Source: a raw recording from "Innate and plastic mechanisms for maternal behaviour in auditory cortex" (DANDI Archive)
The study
Mouse pups away from the nest emit ultrasonic distress calls, and virgin females can come to retrieve them while co-housed with a mother and litter. The authors image calcium in excitatory or inhibitory neurons of female auditory cortex during tones, recorded pup calls and tempo-morphed calls, asking what is innate and what depends on experience and oxytocin.

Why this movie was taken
It belongs to a set comparing naive baseline with 24 h after retrieval onset. This C57BL/6 virgin was co-housed while slowed pup calls were played, and imaged 24 h after first retrieving. In vivo two-photon imaging; a calcium indicator (type not recorded) in excitatory neurons brightens as calcium rises with firing. One grey panel. Calls with changed inter-syllable intervals were played (the session label names call 61f, listed as a prototype), but sound times are not stored. Excerpt: raw frames 521-754 of 1620, 3.9 frames/s, 230 frames over 58.62 s. Five-frame running mean (1.3 s), slight smoothing, fixed contrast; brief events are blurred in time. No motion or bleaching correction; fine flicker is photon noise. Scale unknown; picture may be rotated or mirrored. Not chosen for content, so it may be uneventful.

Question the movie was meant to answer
Which excitatory cells, if any, change in brightness while morphed calls are played, when, and for how long?

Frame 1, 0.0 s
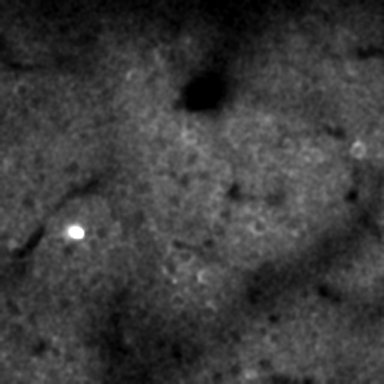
This is a patch of auditory cortex in a living female mouse, probably layer 2/3, where excitatory neurons receive sound-driven thalamic and cortical input and pass it on through local and long-range axons. When such a neuron fires, calcium enters through voltage-gated channels and binds the indicator, which brightens within a fraction of a second and fades more slowly as calcium is pumped out. Sparse firing is typical of this layer in other studies, so a call may engage only a few cells.

The neurons now look mostly quiet: several appear as faint rings, because the indicator fills the cytoplasm but largely spares the nucleus, amid a diffuse glow from mingled dendrites and axons. Blood vessels carry no indicator, so a large vessel, probably penetrating, and finer branches stay dark; the broad dim bands are probably shadows of vessels above.

One compact cell body beside a thin vessel is saturated right through its centre. It could be firing strongly, or be an overfilled, unhealthy cell with indicator in its nucleus; only a later fall in brightness would favour activity. The experiment asks whether tempo-altered pup calls recruit particular cells a day after this virgin began retrieving.

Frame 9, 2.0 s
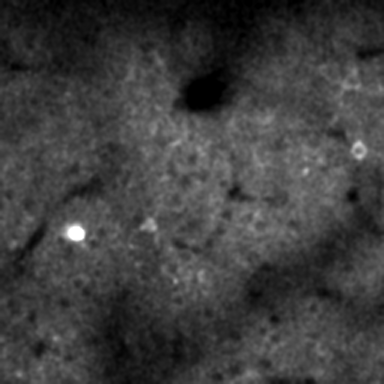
Several excitatory neurons are becoming active on different schedules. One near the saturated cell has probably fired a short burst: its soma, barely visible at first, brightens from about 0.5 s, peaks near 1.5 s and has lost about a third of that rise by 2.0 s. The triangular outline and faint processes suggest a pyramidal cell whose body and proximal dendrites filled with calcium together, as happens when spikes propagate back into dendrites. The frame averaging could stretch an event of well under a second to this length.

The ring-shaped neuron near the opposite edge brightens steadily, by about two thirds over the interval, and above it a triangular outline begins to appear only at 1.8–2.0 s. The saturated cell dims until about 0.8 s, then recovers and is wider by 2.0 s, so its signal is not fixed. A small ring below the large vessel fades meanwhile.

Vessels and dark nuclei elsewhere stay recognisable and in place, so calcium explains these separate time courses better than a shift in depth. A call response cannot be claimed without sound times.

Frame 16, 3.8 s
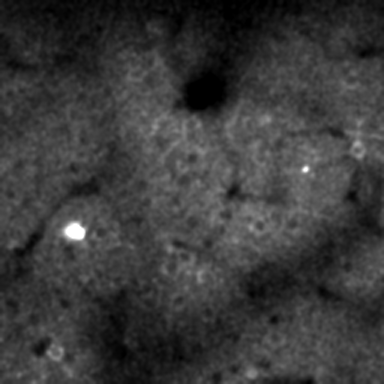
Neurons scattered across the field brighten nearly together, so the local network is probably passing through a brief collective event. The neuropil glow, which pools calcium from mingled dendrites and axons, rises by about 6–11% in every part of the field by 2.8 s and is below its starting level by 3.8 s. The edge ring cell peaks with it at about 2.8 s and has lost more than half of that signal by 3.8 s. Above it a triangular pyramidal neuron shows its soma and a dendrite running toward the capillary, then fades just as fast. The saturated cell reaches its widest near 3.1 s and declines only slightly.

A tiny spot appears at 2.0 s, saturates by about 3 s and stays bright, probably an active neurite seen end-on. A straight neurite shows near 3.1 s, and a ring-shaped neuron beside a small vessel emerges by 3.8 s. The triangular soma that fired first is nearly gone by 2.8 s, while the others peak.

The central vessel and nuclei keep their outlines, so loss of focus explains little of this. Shared synaptic input would recruit such a set of cells; a call, movement or spontaneous drive could supply it.

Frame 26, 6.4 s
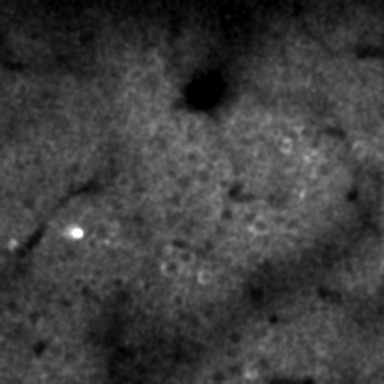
The collective event is over and its cells are clearing calcium, each at its own rate. The edge ring cell is down to a faint outline by about 4.6 s. The tiny spot is at half its brightness near 4.8 s and gone by 5.4 s. The saturated cell declines smoothly throughout, losing about half its signal by 6.4 s and shrinking to a core with a dim fringe. Such a slow fall, with the neighbouring vessel still in place, favours a real calcium load over an inert, overfilled cell; a stronger burst or weaker pumping would prolong it.

New activity may then be starting. By 6.4 s a ring-shaped soma and several spots around it brighten near where the tiny spot had been, while the ring cells beyond the central vessel change little. Locally connected excitatory cells sharing input could do this, or these may be one cell and its branches. The central vessel keeps its position and the field looks much as it did, so entry of new cells into focus is the weaker explanation.

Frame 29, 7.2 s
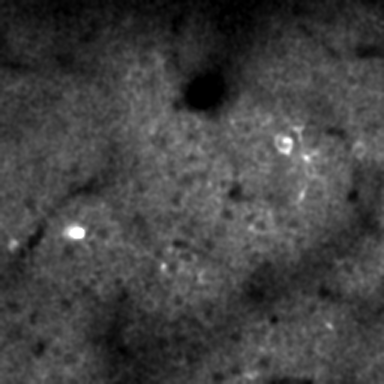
One excitatory neuron is probably firing, making it the strongest activity candidate so far. The ring-shaped soma picked out at 6.4 s stays in place and roughly triples its signal by 7.2 s, most strongly on one side, while its nucleus stays darker. Calcium entering with a run of spikes, faster than pumps remove it, would lift the cytoplasmic signal this way. The frame averaging makes the rise look slower than it was.

The spots beside it now resolve into a forked process, a bright knot and a short neurite, so my "group of neighbouring neurons" was probably one or two cells' branches. They are mostly bright by 6.7–6.9 s, while the soma is still climbing, and may belong to another neuron.

The rest of the circuit takes part too. The neuropil glow rises across the field by roughly a tenth, and the saturated cell, which had been declining, brightens and widens again by about half. The vessels and nuclei hold their pattern, so a second collective event like the one near 2.8 s fits better than a change of depth.

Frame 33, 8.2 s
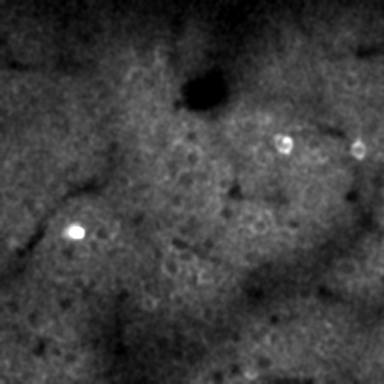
The second collective event passes its peak, and the cells it engaged now separate in time. The forked process, bright knot and short neurite fade sharply between 7.4 and 8.2 s, as does the neuropil glow, while the candidate soma peaks near 7.4 s and has dimmed only slightly by 8.2 s. Thin branches have more membrane pumps per volume than a soma, so they should clear calcium first; if the branches belong to another neuron, that cell may simply have stopped firing earlier.

The edge ring cell joins late. It is faint at 7.2 s, brightens round its whole rim from about 7.7 s and more than doubles by 8.2 s, with a short process at its tip, as the neurites fall. Its rise after the others suggests that it is recruited later, or driven by a different input, rather than sharing every spike.

The saturated cell levels off around 7.9 s. A capillary looks longer and a few faint rings emerge, so small changes of depth are possible, but the vessels and nuclei otherwise match the preceding frames and cannot account for cells moving in opposite directions.

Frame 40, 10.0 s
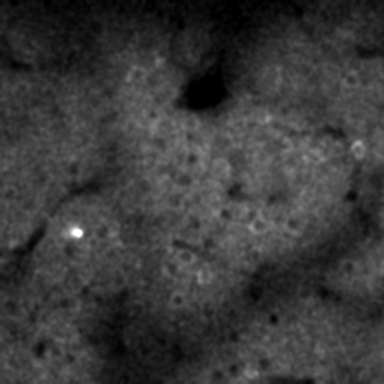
The strongest activity candidate has now declined, as expected if its firing stopped and pumps cleared the calcium. Its soma dims steadily from 8.2 s, is at half its peak by about 9.2 s and has almost merged with the neuropil by 10.0 s, giving a visible episode of between three and four seconds since about 6.4 s.

The ring cell near the edge follows a different course. It keeps brightening to a peak near 9.0 s, about a second and a half after the candidate, then loses more than half its signal by 10.0 s, though its rim remains visible. Two somata that overlap in time but peak so far apart must have fired on separate schedules.

The saturated cell falls over the same interval to about half, this time after a clear rise, which is what I asked for as evidence of activity. The central vessel and the dim ring cells beside it stay in view throughout, so calcium clearance explains these declines better than lost focus. Whether a call drove them remains unknown.

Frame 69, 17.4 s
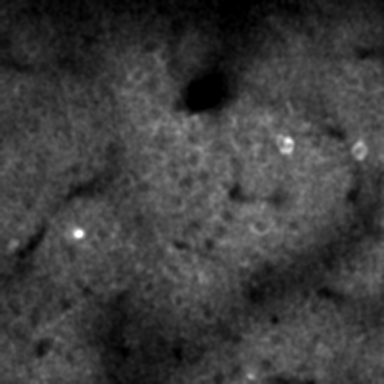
Two excitatory neurons have fired within a second of each other after several quiet seconds. The ring cell near the edge fades by 11.3 s and is almost invisible around 14–16 s. It starts to brighten at about 16.5 s and is bright again by 17.4 s. A second soma appears only at about 17.3 s. It lies where the earlier candidate was and is again brightest on one side, so it is almost certainly the same neuron in a second burst. Both have bright rims around darker centres, as expected if spike-driven calcium filled the cytoplasm. This time the edge cell leads, whereas it lagged the same partner near 8 s, so loosely shared input is likelier than one cell driving the other.

Calcium explains the edge cell well: at 14.8 s nearby capillaries and the lower ring cells look much as they did at 10.0 s, yet it is nearly invisible. At 17.4 s the lower rings blur a little and a few fine neurites appear, so a slight tissue movement may accompany this activity.

The saturated cell dims to a minimum near 12.3 s and brightens briefly at 13.8 and 16.4 s, probably from small bursts.

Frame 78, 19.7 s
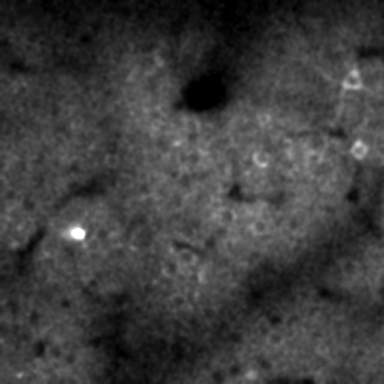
A new collective event is building, and its clearest member is a pyramidal neuron beyond the edge ring cell. Its outline is faintly visible from 18.9 s, then its triangular soma and several dendrites brighten together between 19.5 and 19.7 s. Its shape and position match the triangular cell that lit up weakly near 2.8 s, so this is probably its second episode. Spikes invading the dendrites and opening calcium channels there would fill soma and branches together.

It is not alone. The saturated cell more than doubles its signal from 18.2 to 19.2 s, the edge ring cell, which had dimmed to about a third by 18.4 s, climbs back above its 17.4 s level, and a crescent-shaped soma emerges from about 19.0 s, slightly before the triangular cell. Such staggered recruitment over about a second fits shared network drive better than one cell exciting the rest.

The second soma of the 17.4 s pair peaks near saturation at about 18.2 s and is gone by 19.5–19.7 s. It falls faster than after its first burst and its rim breaks into an irregular shape, so a slight depth shift probably sharpened the drop, although its firing may also have ended.

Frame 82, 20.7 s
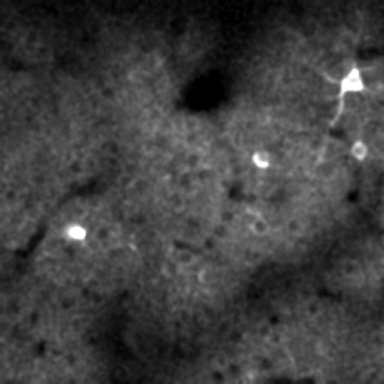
The pyramidal neuron is firing hard, the clearest activity so far. Its soma brightens from a thin-rimmed triangle to near saturation by about 20.5 s, and its thick dendrite brightens in step as far as the capillary, with a fainter stretch beyond that is probably the same process. Spikes invading the dendrites would load soma and branches together. Its centre brightens too, perhaps from cytoplasm above or below the nucleus.

The crescent-shaped soma, which was already rising before the pyramidal cell, climbs mainly between 19.7 and 20.2 s and then levels off near the display limit. The edge ring cell between them and the vessel gains roughly another quarter and peaks at about 20.5 s, and the saturated cell keeps widening. The neuropil glow rises with them, by about 4% far from these cells and more than 10% around them.

The whole group therefore crests together, as expected if common input reaches many neurons but drives a few strongly. Vessels and nuclei stay in place, so depth cannot explain these rises. Clipping hides the true peaks, and no sound can be assigned.

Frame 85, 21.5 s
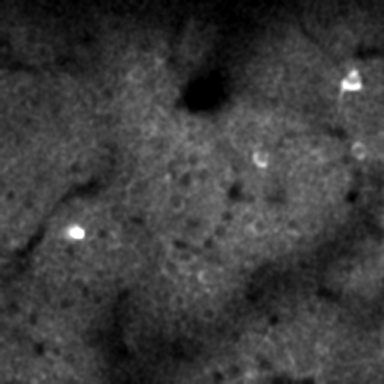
The collective event is ending and its neurons are beginning to clear calcium. The edge ring cell drops by more than half from 20.7 s and the crescent soma by nearly half, mostly after 21.0 s, while the pyramidal soma has lost only about a quarter by 21.5 s; the neuropil glow falls with them. The slower start in the pyramidal cell fits a larger calcium load, with clipping hiding part of its early decline.

Within that neuron the branches go first: the stretch beyond the capillary is nearly lost by 21.0 s, the side dendrites by 21.2 s, and the thick dendrite is a faint stub by 21.5 s. Thin dendrites clear calcium faster than somata because they have more membrane pumps per volume, which fits this order. The soma's base stays saturated while its centre dims, so the nucleus shows again.

A nearby capillary looks longer, so a small depth change may have trimmed the finest branches. The vessels and nuclei otherwise keep their pattern, and four cells falling at different rates point to clearance rather than lost focus.

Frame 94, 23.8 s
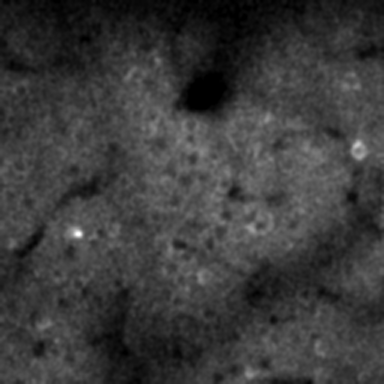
The pyramidal neuron has probably stopped firing and is now clearing its calcium. Its soma is at half its peak by about 22 s and only a faint, broken outline by 23.8 s, but it stays triangular and in place through 23.0 s while nearby vessels change little, so most of this decay is unlikely to be lost focus. The crescent soma fades sooner, nearly gone by 22.5 s, which fits a shorter or weaker burst. The saturated cell declines smoothly alongside them to a small core, so the same clearance probably explains it.

The edge ring cell takes a different course: it reaches its dimmest at about 22.5 s, then its whole rim brightens between 23.0 and 23.8 s. It was already a recognisable ring when dim, so renewed firing is likely. The neuropil glow stays flat during this rise and no other cell joins it, so the edge cell can also fire on its own, outside the collective events.

Depth adds slight uncertainty late on, since a ring-shaped soma becomes clearer below the central vessel and a fine neurite appears near the crescent's position.

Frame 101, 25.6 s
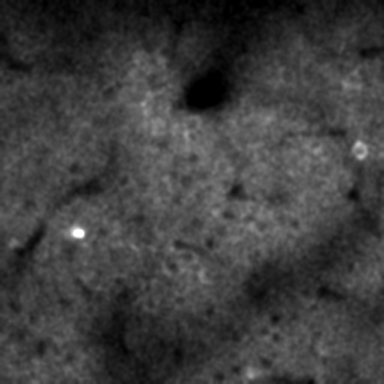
A short quiet spell ends and another collective event is beginning. The edge ring cell peaks near 24.1 s and loses about 40% by 25.1 s while its ring stays complete, as expected when firing ends and pumps clear calcium. It then turns up again by 25.6 s. The saturated cell, at its smallest near 24.3 s, brightens steeply from about 25.2 s and more than doubles by 25.6 s. The first specks light up beside the large vessel at the same time, and the neuropil glow rises across the field. Rises that begin within about half a second in separate places suggest shared drive.

The tissue also slips sideways slightly, by much less than a soma's width, and the ring below the central vessel blurs, so the animal may be moving. Movement could alter focus a little, but it would not brighten separate cells and the neuropil together so easily; it might instead accompany a change of brain state that excites them.

The pyramidal neuron stays at its faint outline, so it is not part of this onset.

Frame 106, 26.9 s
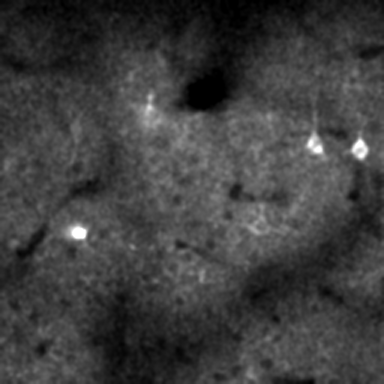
At least four excitatory neurons fire almost together, the broadest recruitment so far. The soma beside the capillary is only a faint smudge at 25.6 s. It passes half its peak by about 26.0 s and is near saturation at 26.6 s, then dips slightly. Its slender process, probably the apical dendrite, fills past the capillary as spikes load soma and branch. The edge ring cell rises from the same moment but more gradually, more than doubling and still near its maximum at 26.9 s, with a short process at its tip.

Neurites beside the large vessel brighten steadily through the interval, and the saturated cell widens again to about 26.6 s. A branched cluster joins below the central vessel only at 26.6–26.9 s. The neuropil stays raised across the field, so this is another collective event with a spread of onsets of about a second. Common input fits this well, perhaps a call, but movement or spontaneous network drive could do the same.

The faint triangular pyramidal neuron stays dim, so membership differs from the event near 20.5 s. The tissue also slips slightly here, which may affect the late cluster most.

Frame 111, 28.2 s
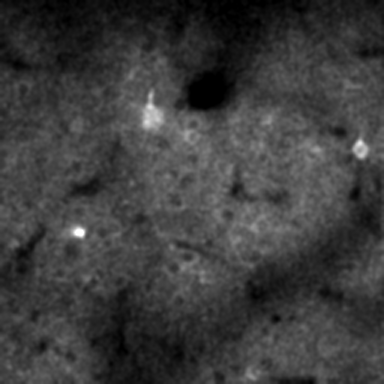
The neurons recruited together now peak and decline one after another. The soma beside the capillary falls from near saturation at 26.9 s to a smudge by about 27.9 s, and its apical process is lost with it. Its whole episode lasts about 1.5 s at half height, barely longer than the averaging window, so it was probably a very brief burst. The edge ring cell peaks near 27.1 s and has lost about 40% by 28.2 s, as its pumps begin to outpace calcium entry.

Beside the large vessel, what I called neurites is a pyramidal neuron's thick process, because its soma fills in below and peaks at about 27.4–27.9 s. The branched cluster below the central vessel is brightest at 27.6 s, then fades. The saturated cell shrinks from 26.9 s. A spread of peaks over about a second suggests a shared input whose effect differs from cell to cell.

Focus is least secure here: the tissue is at its greatest sideways slip, still a small fraction of a soma, the nuclei below the central vessel blur, and ring-shaped neurons emerge nearby. Some of the cluster and the new rings may therefore be cells crossing the plane.

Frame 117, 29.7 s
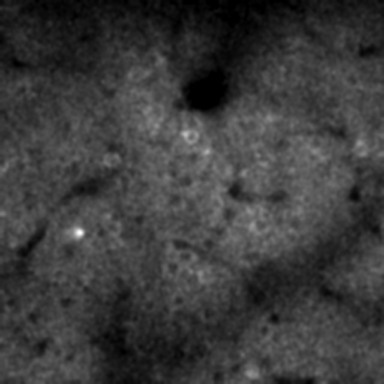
The collective event is dying away, and its neurons are probably clearing calcium. The pyramidal neuron beside the large vessel loses most of its signal by 29.4 s and has almost merged with the neuropil by 29.7 s. The edge ring cell keeps falling from 28.2 s, to half of that level by about 28.8 s and a faint, soft ring by 29.7 s. The saturated cell fades to a core with a dim fringe. These three fall together as the tissue slides back toward its earlier position and the nuclei sharpen again, so lost focus explains the decline poorly, although the movement could add to the edge cell's loss of its crisp rim.

One small ring-shaped neuron below the large vessel goes the other way. It had been rising as the others peaked, is bright by 28.7 s and stays bright, so it probably fires later than the rest or belongs to a different group. A spot next to it, perhaps a neurite, is brightest at about 29.4 s and dims slightly. Another ring cell near a lengthening vessel is more likely just entering focus.

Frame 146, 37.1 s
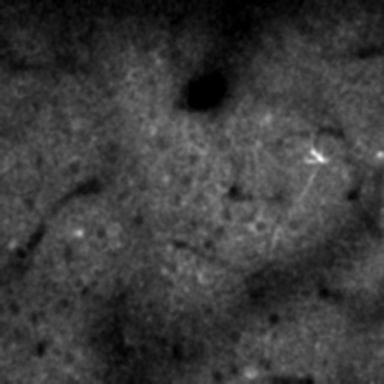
A neuron near the capillary has probably just fired a burst, which filled a forked set of processes and a long, thin branch with calcium. Nothing stands out there at 35.8 s; the fork appears by 36.3 s and is saturated by 36.8–37.1 s, when a straight neurite runs from it past the lower ring cells, fading with distance. Spikes invading the branches would light them together like this. The central vessel and the lower ring cell look much as they did at 35.8 s, so focus alone explains it poorly. No rounded soma is visible, so the fork is probably a dendritic branch point or the edge of a cell body. A spot nearer the field's edge brightens at the same time, perhaps another responding neuron or its neurite.

The small ring cell below the large vessel peaks near 30.7 s, dims by 32.3 s, peaks again near 34 s and is nearly gone by 35.8 s. Two such peaks in a stable field fit two bursts. The saturated cell and the edge ring cell, by contrast, decay to their lowest levels by about 31 s and then stay flat, so neither follows the small cell and the collective activity has stopped.

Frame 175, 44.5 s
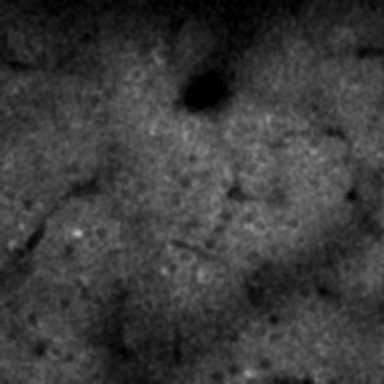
A small neuron below the large vessel has probably fired a burst and is now clearing its calcium. It hardly stands out at 39.7 s, becomes a bright ring by 41.0 s, peaks at about 41.5 s, most intense on one side, then falls to half by about 43 s and to a faint ring at 44.5 s. Its darker nucleus and outline stay recognisable through the fall, and the lower ring cells and central vessel remain in view, so pump-driven clearance explains it better than lost focus. It is the ring cell that brightened near 30.7 and 34 s, now in its strongest burst. Its neighbours do not join in, so this is a solitary event rather than a collective one.

The forked processes, their long branch and the edge spot have all vanished by 38.4 s. The fork's episode lasts only about 1.4 s, little more than the averaging window, so its true calcium rise was probably brief; thin branches also clear calcium quickly. The surrounding vessels and nuclei hold their pattern meanwhile, which supports a real transient. The saturated cell stays a small core.

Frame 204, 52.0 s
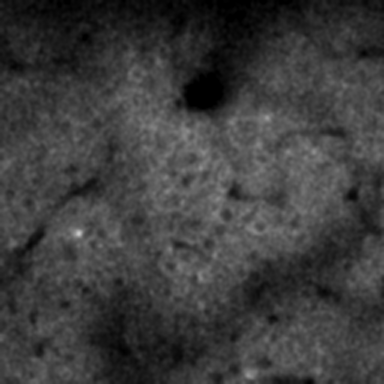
The excitatory neurons have returned to a mostly quiet state, with no convincing strong burst. The small neuron below the large vessel loses its faint ring by 45.8 s, as expected once its calcium has cleared. A weak glow returns at its position from about 51.5 s, roughly a quarter of its earlier peak, while the neuropil rises slightly, so a few spikes are possible.

The lower ring cell beside the central vessel keeps its dark nucleus and modestly bright rim throughout. It gains a one-sided patch around 50–50.7 s that is gone by 52.0 s. A few spikes could do this, but so could a neurite crossing the focal plane. Many dark nuclei are visible near the central vessel by 52.0 s, so this quiet is not simply a loss of focus.

The saturated cell stays a small, bright core at a steady level. That steady core is probably its resting indicator signal, since its earlier wide, saturated phases rose and fell with other neurons. Without sound times, the silence cannot be read as failure to respond to calls.

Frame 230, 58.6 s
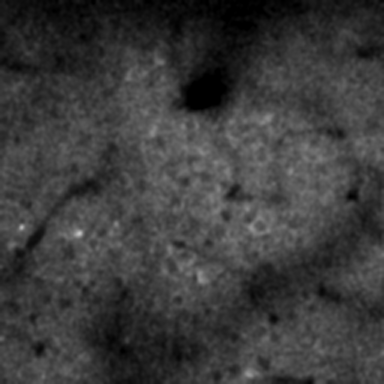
The excitatory neurons stay mostly quiet to the end of the excerpt, with only small local changes. Across the thin vessel from the saturated cell, a compact spot appears from about 54.5 s, peaks at 55.3 s, is weaker around 56.3–57.6 s and brighter again at 58.6 s. An active neurite seen end-on could do this, but no soma or branch fills with it, and the adjoining vessel becomes more continuous, so a structure crossing the focal plane is possible.

In the lower group, a one-sided patch fades by 55.3 s, then brightens modestly by 57.6–58.6 s, perhaps from a few spikes. The lower ring cell keeps its bright rim and dark nucleus. The saturated cell stays a small core, which is probably its resting level.

Over the whole minute, activity was concentrated in the first half. Several neurons and the neuropil rose together near 3, 7, 20.5 and 26–27 s, with the pyramidal cell near 20 s the clearest member, whereas later bursts, such as the small neuron's near 42 s, were solitary. Without sound times, none of these can be assigned to a call.

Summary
Excitatory neurons in auditory cortex pool thalamic and local input. When they spike, calcium enters faster than pumps remove it, so the indicator brightens and then fades. In the first 31 s a few neurons fired in collective events, during which the neuropil glow also rose across the field (about 2–12%, depending on region). Near 2.8 s the edge ring cell, a triangular pyramidal neuron, the saturated cell and a small spot rose together. Near 7.4 s a ring-shaped neuron and nearby neurites rose, the edge cell following at 9 s. After a weaker episode at 17–18 s with the edge cell and the same ring-shaped neuron, the triangular, crescent, edge and saturated cells peaked near 20.5 s. The edge cell fired alone at 24 s. At 26–28 s a soma beside the capillary, the edge cell, the saturated cell, a pyramidal cell beside the large vessel and a lower cluster followed one another. After 31 s activity was solitary: a small neuron (30.7, 34 and 41.5 s) and forked processes with a spot at the edge (37 s). The tissue slipped sideways by less than a tenth of a soma, and vessels and nuclei kept their pattern, so depth changes explain little, except perhaps around 18 and 27–28 s.

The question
Partly. The movie shows which cells changed, when and for how long, but not whether calls drove them, because sound times are missing. The best cases, with duration at half height, are the triangular pyramidal neuron (peak 20.7 s, about 2 s), the crescent soma (21 s, about 1.8 s), the ring-shaped neuron (7.4 and 18.2 s, about 2.4 and 1.6 s), the small neuron (41.5 s, about 2.4 s), the soma beside the capillary (26.6 s, about 1.5 s) and the edge cell (peaks near 2.8, 9, 17.4, 20.5, 24 and 27 s). Averaging lengthens these values and clipping hides some peaks. Experience effects cannot be judged from this recording alone.

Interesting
1. Cell bursts in the first half mostly coincide with field-wide neuropil rises, though membership changes from event to event. Sensory responses in rodent auditory cortex are reported to occur within brief network events, and in slices layer 2/3 joins such events only variably (PMC4168681). These could be call responses, spontaneous events or effects of movement, although locomotion on average suppresses this cortex (PMC10499203). I am fairly sure of the coincidence and unsure of its cause. Sound times and a movement record would decide.

2. The saturated cell is probably a working neuron with a high resting signal, not an inert overfilled one. Here it rose and fell near 3, 8, 21 and 27 s, then stayed at a steady core after 31 s. A bright cell beside what appears to be the same vessel also shows steep, separate rises in this mouse's naive recording and in another recording made at the 24 h stage. Bleaching would not produce repeated rises followed by a flat level. My confidence is moderate; a calcium-independent second label would test it.

3. The edge cell joins most collective events, sometimes late (9 s) and sometimes early (17 s), fires alone at 24 s, and is nearly invisible after 31 s while the surrounding vessels are unchanged. It may follow certain calls, adapt, or depend on brain state. Repeated calls interleaved with silence would separate these.

